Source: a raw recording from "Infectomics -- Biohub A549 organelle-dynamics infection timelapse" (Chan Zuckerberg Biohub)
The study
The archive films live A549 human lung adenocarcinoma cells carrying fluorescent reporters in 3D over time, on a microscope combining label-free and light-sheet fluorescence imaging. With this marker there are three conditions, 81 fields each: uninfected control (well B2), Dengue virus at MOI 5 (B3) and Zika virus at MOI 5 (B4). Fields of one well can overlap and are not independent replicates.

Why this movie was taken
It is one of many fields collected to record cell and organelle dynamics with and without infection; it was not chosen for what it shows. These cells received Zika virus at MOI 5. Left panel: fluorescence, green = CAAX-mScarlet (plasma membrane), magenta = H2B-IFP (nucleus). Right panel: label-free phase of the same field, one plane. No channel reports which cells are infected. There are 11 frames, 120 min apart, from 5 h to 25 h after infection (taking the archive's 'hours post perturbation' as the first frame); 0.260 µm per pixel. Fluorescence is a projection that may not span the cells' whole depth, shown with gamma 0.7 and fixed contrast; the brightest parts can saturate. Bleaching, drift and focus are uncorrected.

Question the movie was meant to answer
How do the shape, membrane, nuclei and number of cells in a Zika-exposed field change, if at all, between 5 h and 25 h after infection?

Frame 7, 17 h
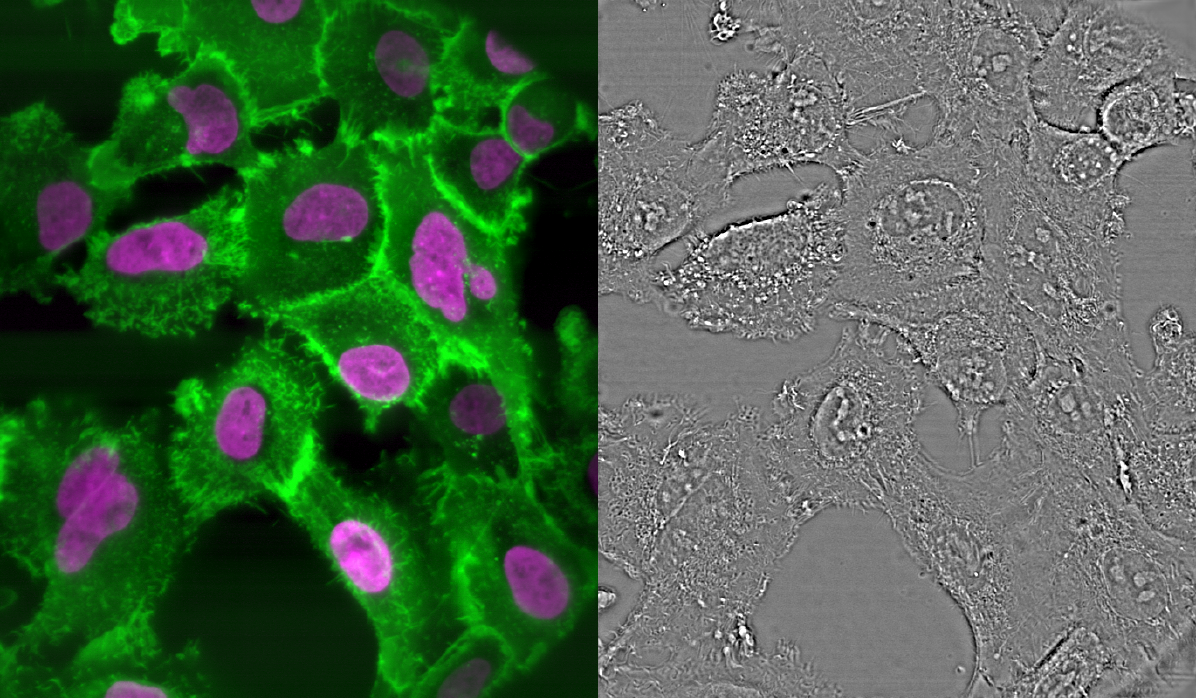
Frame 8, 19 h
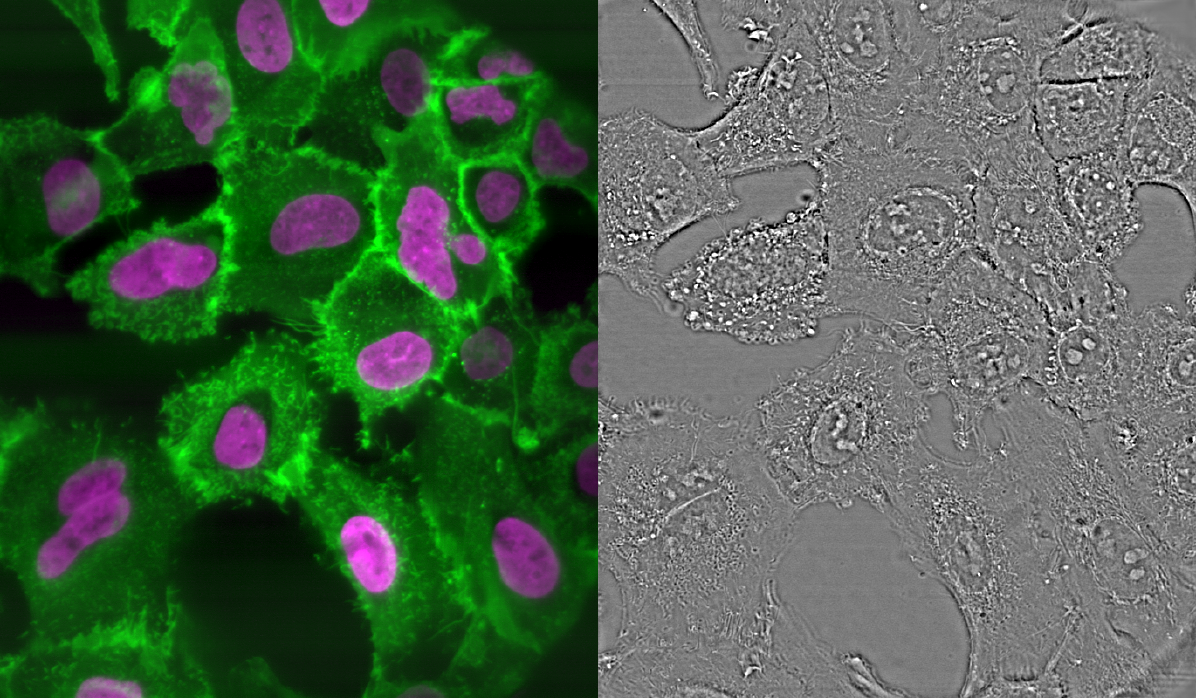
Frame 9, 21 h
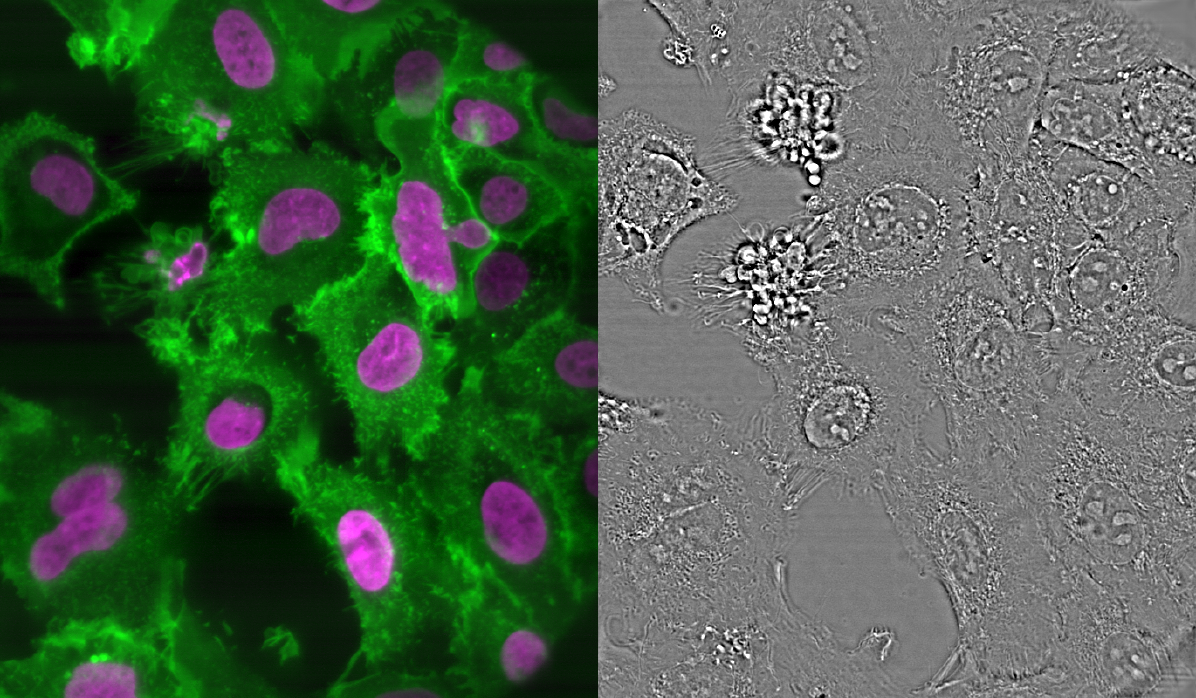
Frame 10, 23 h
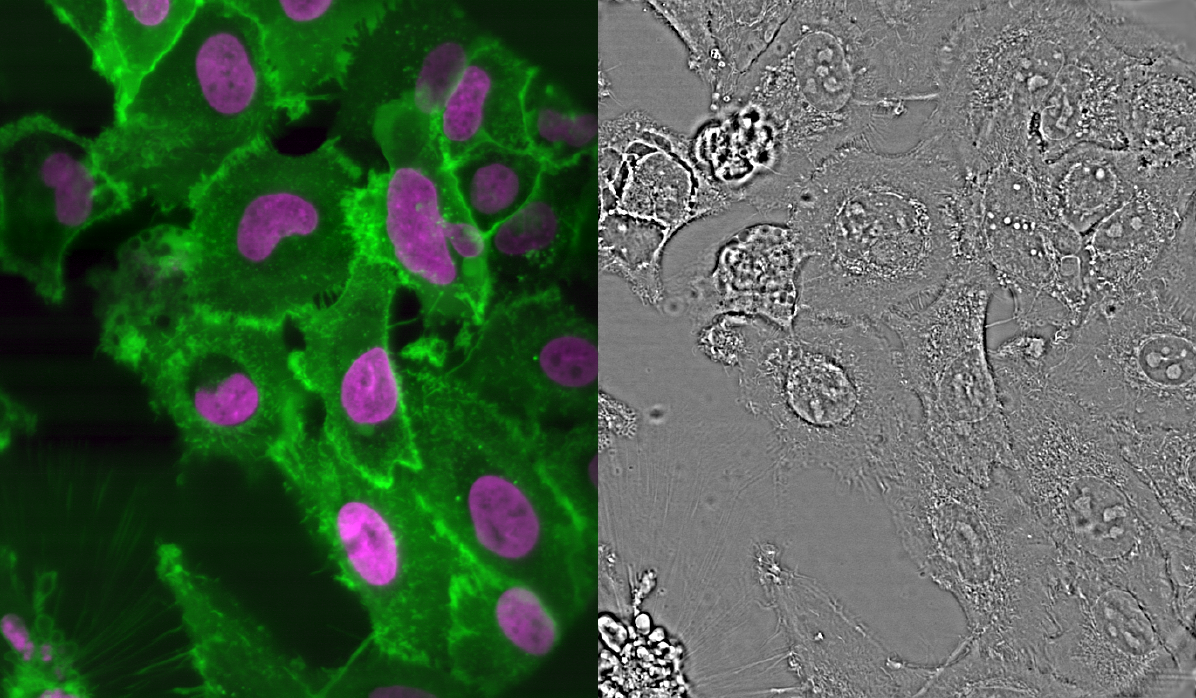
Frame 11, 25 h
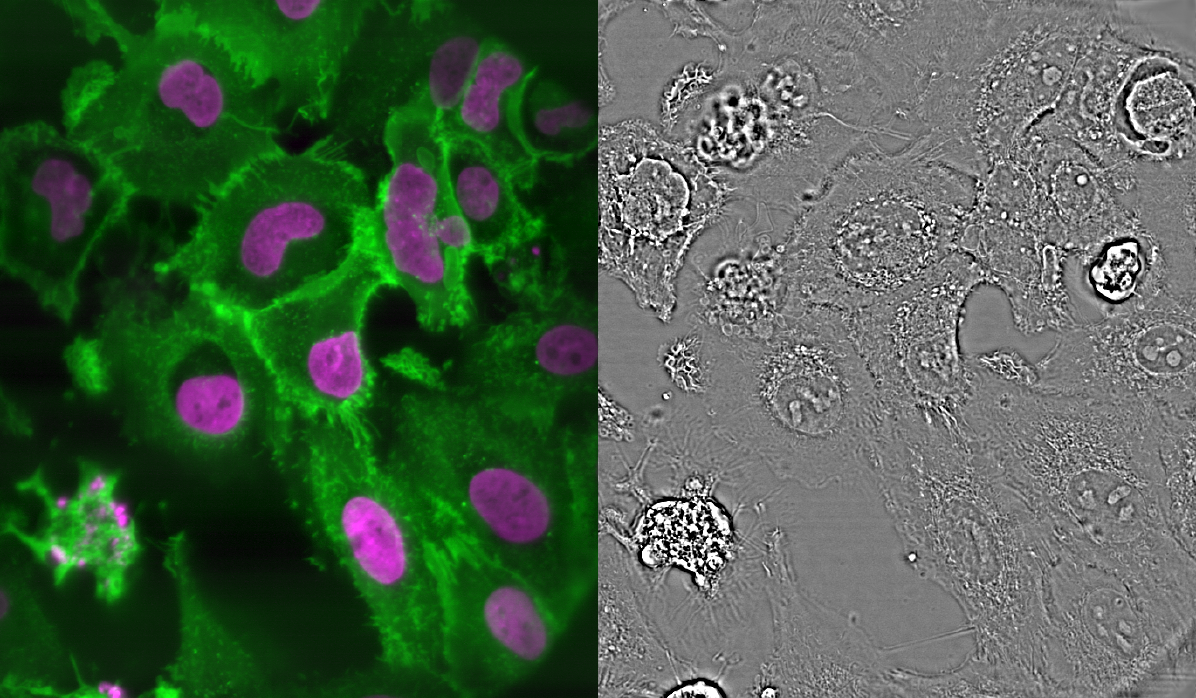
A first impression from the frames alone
Nucleus bends progressively from oval to a deep C shape over 8 h. Seen: the nucleus is near oval at 17 h, bean-shaped at 19 h, indented at 21 h and strongly curved at 25 h, always in the same direction, while the cell stays spread and joined to neighbours. At 17 h a small CAAX-bright spot lies at the nuclear edge on the side that later becomes concave. Inference: a centrosome- or Golgi-centred mass, or a growing viral compartment, presses at a fixed site. The one-way course contrasts with the reversible deformation in the bright-nucleus cell.

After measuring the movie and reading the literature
One nucleus slowly bends into a C
In one cell of a Zika-exposed dish the nucleus changed steadily from an oval to a deep bean shape between about 17 and 25 hours after infection; Zika is already reported to cause this shape by building a compartment beside the nucleus, but this movie cannot show that it did so here.

What is not tested comes first: nothing in this movie marks infection or the contents of the pocket, so the cause is inference.

What is seen is one nucleus, in a spread cell of a Zika-exposed well, that stays oval from 5 to 17 h and then bends on one side into a deep C by 25 h. Solidity goes from 0.985 through 0.966, 0.951 and 0.922 to 0.903, and the pocket grows to 25 µm². Area and integrated H2B hardly change, nothing saturates after the first frame, and the result does not depend on threshold.

The projection could have produced such a picture. In uninfected field 006002 a nucleus shows a deep H2B bite at frames 7-8 and is round at frame 9, while its dark void in the CAAX channel fills the bite and the H2B edge is blurred; the crawling cell in the main movie resembles it. The target differs: its concave edge is sharp, CAAX cytoplasm enters the pocket and the phase outline follows the bend. The bend is therefore very probably real, though only the 3D stack can exclude tilt.

Is it viral? Bent and lobed nuclei occur in every field and bulk concavity does not separate conditions. Tracks that start oval and end concave number 5 of 28 in two ZIKV fields, 0 of 53 in three control fields and 0 of 19 in one DENV field at one cut-off; at a looser one, 6 of 28 against 3 of 53. The excess points toward Zika, but the cut-offs were chosen after viewing, each condition is one well, and only the target has the smooth course. Against a viral body, phase texture and CAAX in the pocket are not distinctive. The CAAX spot at 17 h is real but cannot be followed as one structure.

The viral reading would be ordinary. In fixed SNB19 cells Zika builds a large centrosome-associated compartment beside the nucleus, in 23% of infected cells at 12 h and 79% at 24 h, and the nucleus is typically concave and bean-like beside it (PMC8699624). In A549, about 80% of infected cells have one-sided replication vesicles at 24 h (PMC13288479). Vimentin-linked dysmorphia without virus, also reported in A549 (PMC11647624), is the chief rival.

I put the viral compartment at about 50% and an ordinary indentation at about 35%. Left as new is at most the live course in one A549 nucleus. An ER or dsRNA label, the 3D stack and blind scoring of all 243 fields would decide.

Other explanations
1. Ordinary centrosome/Golgi/vimentin-side indentation unrelated to virus, about 35%. For: bent, notched and bilobed nuclei occur in all three uninfected fields (solidity below 0.95 in 20-36% of late control observations against 31-42% in ZIKV fields, segmentation merges included), and at looser cut-offs 3-4 of 53 control tracks end concave; vimentin at nuclear concavities is reported in cancer cells, and vimentin-dependent dysmorphia in A549 after TGF-beta. Against: 0 of 53 control tracks at the stricter cut-offs. Not tested directly.
2. General stress aggresome without a viral compartment, about 7%: same position expected; not testable here.
3. Neighbour pressure, spreading or migration forces, about 5%: the cell shifts left, but in frames 8-10 the pocket faces its own cytoplasm, not a cell edge. No force measurement.
4. Projection, focus or rotation of an already curved nucleus, about 3%: argued against by the sharp concave edge, CAAX in the pocket, stable area and H2B, and the phase boundary following the bend. Not wholly excluded without the 3D stack.

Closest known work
Nearest: PMC8699624 (opened). ZIKV in SNB19 cells, fixed at 12 and 24 h; viroplasm beside the nucleus, centrosome associated, 'the nucleus is typically distorted into a concave bean-like shape adjacent to the viroplasm' (cites its Figure 1 and Movie S1; figures not viewed). Same: virus, timing, shape, one-sidedness. Differs: other cell type, fixed and stained, compartment identified. Left as new: at most one live A549 nucleus followed through the bending, with cause unmarked.
PMC13288479 (opened): ZIKV and WNV in A549; asymmetric replication vesicles at the MTOC with a vimentin cage, about 80% of ZIKV-infected cells at 24 h. Nuclear bending not in the passages read.
PMC10754076 (opened): live ER imaging at 2 h intervals from 16 h in HeLa; perinuclear compartments of 50-300 µm². Nuclear bending not in the passages read.
PMC13517270 (opened): NS3 alone builds a similar compartment; the viral one is toroidal with the centrosome in its core.
PMC11647624 (opened): vimentin at nuclear concavities in MDA-MB-231; vimentin-dependent dysmorphia in A549 after TGF-beta; no virus.
PMC10766649 (opened): SUN2 in flavivirus cytoskeleton remodelling; no nuclear-bending passage found.

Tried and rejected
Correction: my first search allowed no gaps and missed the bent nucleus in ZIKV 002006 because it merges with a neighbour at frame 7. It gave 1 clean case of 28 against 0 of 48, and I called that no difference. Gap-tolerant tracking gives a suggestive, cut-off-dependent excess instead. Excluding the main movie, which was picked for this cell, ZIKV 002006 alone against controls gives p = 0.004-0.096 over the settings. Track linking is automatic and was not checked by eye for the non-candidate tracks; control fields are more crowded and merges may hide cases.
Bulk solidity: late fraction below 0.95 is ZIKV 0.31, 0.42; DENV 0.38; control 0.36, 0.20, 0.35: no separation.
Phase evidence for a compartment: by eye the pocket looks like a zone rimmed by granules at 23-25 h; measured texture (SD 33.0, 38.0) lies within the ranges 16-38 and 19-48 elsewhere around the nucleus.
The crawling cell and control 006002 as true reversible bends: not accepted, because CAAX shows the nuclear void still largely filling the bite. This weakens the first reader's contrast with a reversible deformation.

